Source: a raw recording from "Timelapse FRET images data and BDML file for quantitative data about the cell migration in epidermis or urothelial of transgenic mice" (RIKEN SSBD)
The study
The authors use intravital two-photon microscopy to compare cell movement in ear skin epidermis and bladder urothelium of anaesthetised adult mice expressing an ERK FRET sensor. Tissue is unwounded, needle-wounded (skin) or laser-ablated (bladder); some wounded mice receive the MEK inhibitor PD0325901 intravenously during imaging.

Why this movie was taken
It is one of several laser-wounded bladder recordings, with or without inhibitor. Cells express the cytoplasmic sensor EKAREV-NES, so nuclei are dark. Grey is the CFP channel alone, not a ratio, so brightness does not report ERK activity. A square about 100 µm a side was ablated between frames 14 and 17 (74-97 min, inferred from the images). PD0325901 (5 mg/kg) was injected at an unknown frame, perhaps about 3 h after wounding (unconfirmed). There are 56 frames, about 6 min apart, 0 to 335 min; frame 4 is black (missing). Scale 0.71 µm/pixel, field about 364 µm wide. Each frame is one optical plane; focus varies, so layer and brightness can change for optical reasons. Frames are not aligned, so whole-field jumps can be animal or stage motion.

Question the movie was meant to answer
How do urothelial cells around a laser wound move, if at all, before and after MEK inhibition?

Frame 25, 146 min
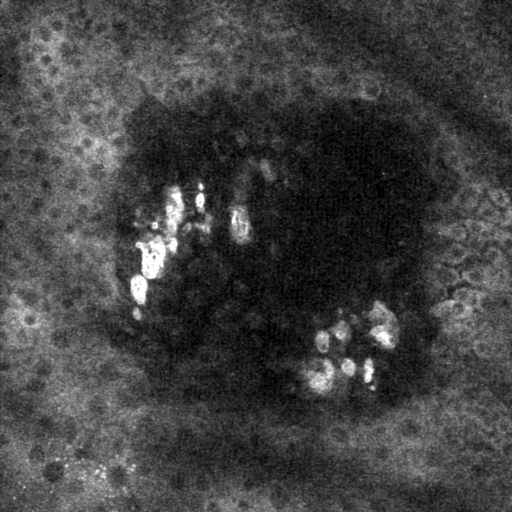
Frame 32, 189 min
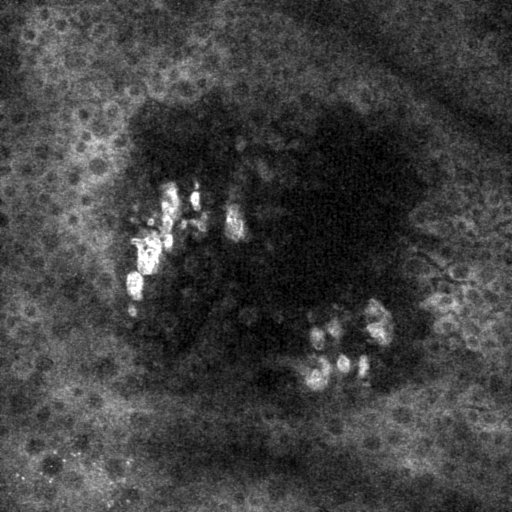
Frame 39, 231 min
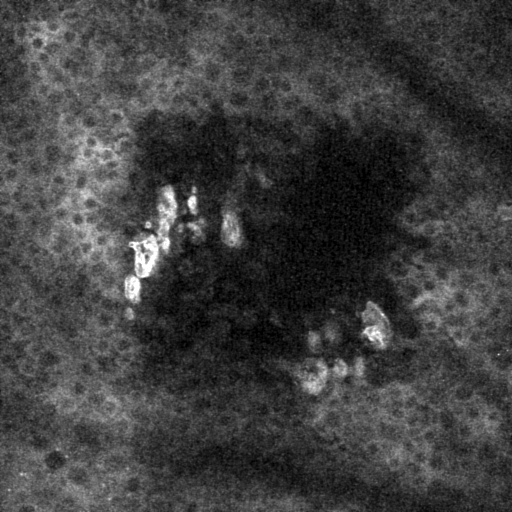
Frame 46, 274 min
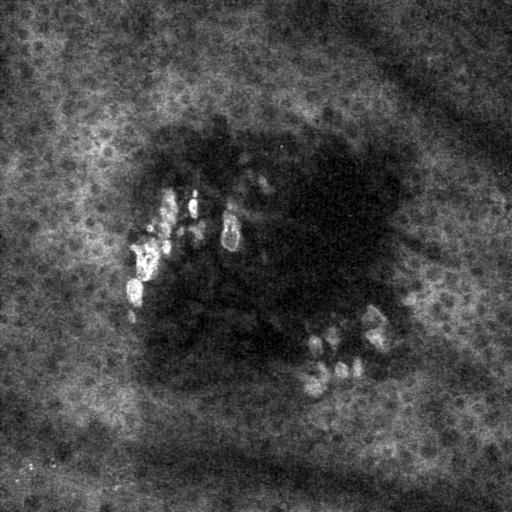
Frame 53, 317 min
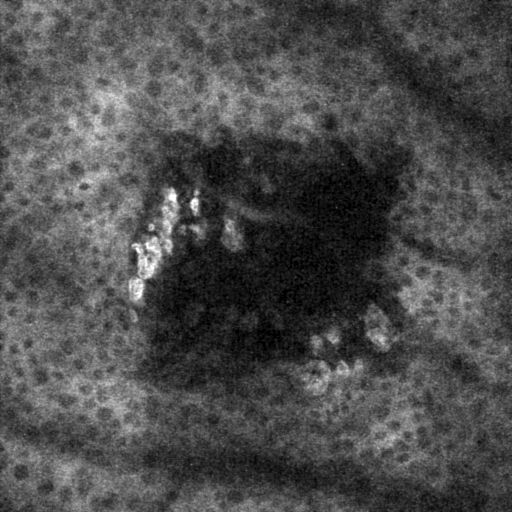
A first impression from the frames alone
Cells far behind the wound edge move at least as far as cells at the edge, while the wall beneath stays nearly still. Seen: relative to the debris, cells 150-200 µm from the wound centre gain about 26 µm woundward between 146 and 317 min, against about 18-22 µm nearer the edge. A wall cleft and a broad dark band hardly move. Known: when leader cells drag a sheet, displacement usually falls with distance from the edge. Inference: many rows may crawl for themselves or be pushed from behind, so the sheet slides over the wall and crowds toward the wound. The alternative is that the edge is held back by coagulated material, or that the near-edge value is biased low by the static wound when patches are tracked.

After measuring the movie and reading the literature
Bladder lining glides; rear cells can outpace wound edge
After a laser wound in a living mouse bladder, cells far behind the edge slide toward the hole over a nearly still wall, and in two of four recordings (not the other two) they move faster than cells near the edge.

First, what went against the idea. The rise of speed with distance from the wound is present in only two of four movies. At matched times it appears in 8 of 8 octants here and 8 of 8 in the undrugged wound, but in 1 of 8 and 0 of 8 in the two other inhibitor movies. A test for local braking, whether debris-bearing octants rise more steeply, gave no support in the two rising movies. Crowding was not seen: counts near the margin fell slightly (0.86x), although the detector barely responds to planted crowding.

In this movie the observation itself holds. With frames locked to the ablation debris, whose two clusters stay in register to a few pixels, the urothelium flows toward the wound from every side out to the field edge. Patches near the margin gain about 21 µm between frames 25 and 53, and those 60-80 µm behind it about 29 µm. Nuclei give about 5 µm/h beside the edge and 11-12 far behind. The visible margin advances about 24 µm, and the wall's dark bands do not move clearly woundward. Flows planted with a static hole were recovered in the right order, and the rise survives without the nearest ring. Single planes from a z-stack could mix layers, and debris registration assumes the debris sits still on the wall. Nuclear size and dark bands argue against both but do not exclude them. Averaging over time hides a sequence: the edge moves first (6.0 against 2.4 µm/h, frames 22-26), and far cells lead by frames 37-41 (14.8 against 9.3).

Seen, then: a sheet many rows deep moving over a nearly still wall, with motion far behind the edge in 4 of 4 movies. Untested: why the profile rises in two and falls in two. A braked front and a wound-wide difference in tissue state are equally likely on this evidence. Nothing here separates crawling from pushing.

The main phenomenon is already the source study's conclusion. A review of Sano et al. 2018 states that all urothelial cells move at about 10 µm/h after laser ablation, independently of ERK but slowed by dasatinib (PMC6387119), and another that urothelium, unlike epidermis, glides over the tissue beneath (PMC7383902). I could not read the paper itself, so a rising profile may or may not be plotted there. What may be left as new is that rise, in 2 of 4 movies. It needs z-stacks, a wall reference and more animals before it means that followers drive closure.

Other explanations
1. Wound-wide state (bladder stretch, wound depth, animal) sets the profile, not a local brake: fits 8/8, 8/8, 1/8, 0/8 octants. 35%, equal to the brake.
2. Tracking bias from the static hole: may affect the nearest 20 µm; planted flows, the visible edge and the slope without the nearest ring argue against it. 5%.
3. The wall contracts and carries the cells: wall bands do not go clearly woundward here. In the no-drug movie one vessel-like line drifts about 6 µm away from the wound, frames 13-50; two other lines scatter. 5%.
4. Different layers in the plane near and far: focus varies, one plane per time point. Nuclear size is constant with distance in this movie and both size classes rise; in the no-drug movie size grows slightly with distance. 10%.
5. Leaders dragging passive followers: fits the edge-first start here and in other3 and the two falling profiles; not the overtaking here. 10%, more for the two falling movies.
6. MEK inhibitor: the rise is strongest without drug and absent in two inhibitor movies; injection frame unknown, so not excluded as the reason those two fall. 5% for this movie.
7. Whole-field flow already present: before wounding no inward flow was found; the noisy estimate was slightly outward. 3%.

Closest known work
Nearest, PMC6387119 (opened): reports the source result, all urothelial cells at about 10 µm/h after laser ablation and ERK-independent; our far cells move at 11-12 µm/h. It gives no speed-distance profile. What is left as possibly new is only the rise of speed with distance, in 2 of 4 movies.
PMC7383902 (opened): says urothelium glides over the interstitium; no profile.
PMC13404738 (opened passages, preprint): cultured epicardial gap closure pushed by growth-driven compression from behind; similar idea, but in vitro, over many hours and needing proliferation.
PMC5990758 (opened passages): cites cell velocity decreasing with distance from the front in cultured monolayers, and finds it set by density; opposite direction to this movie.
PMC7723264 (abstract only): skin scratch wounds closed by sheets of independently migrating keratinocytes; different organ.

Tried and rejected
Debris per octant as a test of the brake: no support in the two movies with the rise. Nuclear density as a crowding test: detector saturates, inconclusive, and the counts near the wound went down, not up. Pre-wound flow as a quiet baseline: noisy because of large frame shifts. Nuclear size as a layer proxy: does not alter the sign of the slope in any movie. First slope script failed on a syntax error and was rerun. Some dark-band profiles jump between neighbouring minima (and the lower band), so single readings are not relied on. Frames 17-21 gave slight outward motion, not pursued. Literature searches for rear cells outpacing a front in vivo found no match.

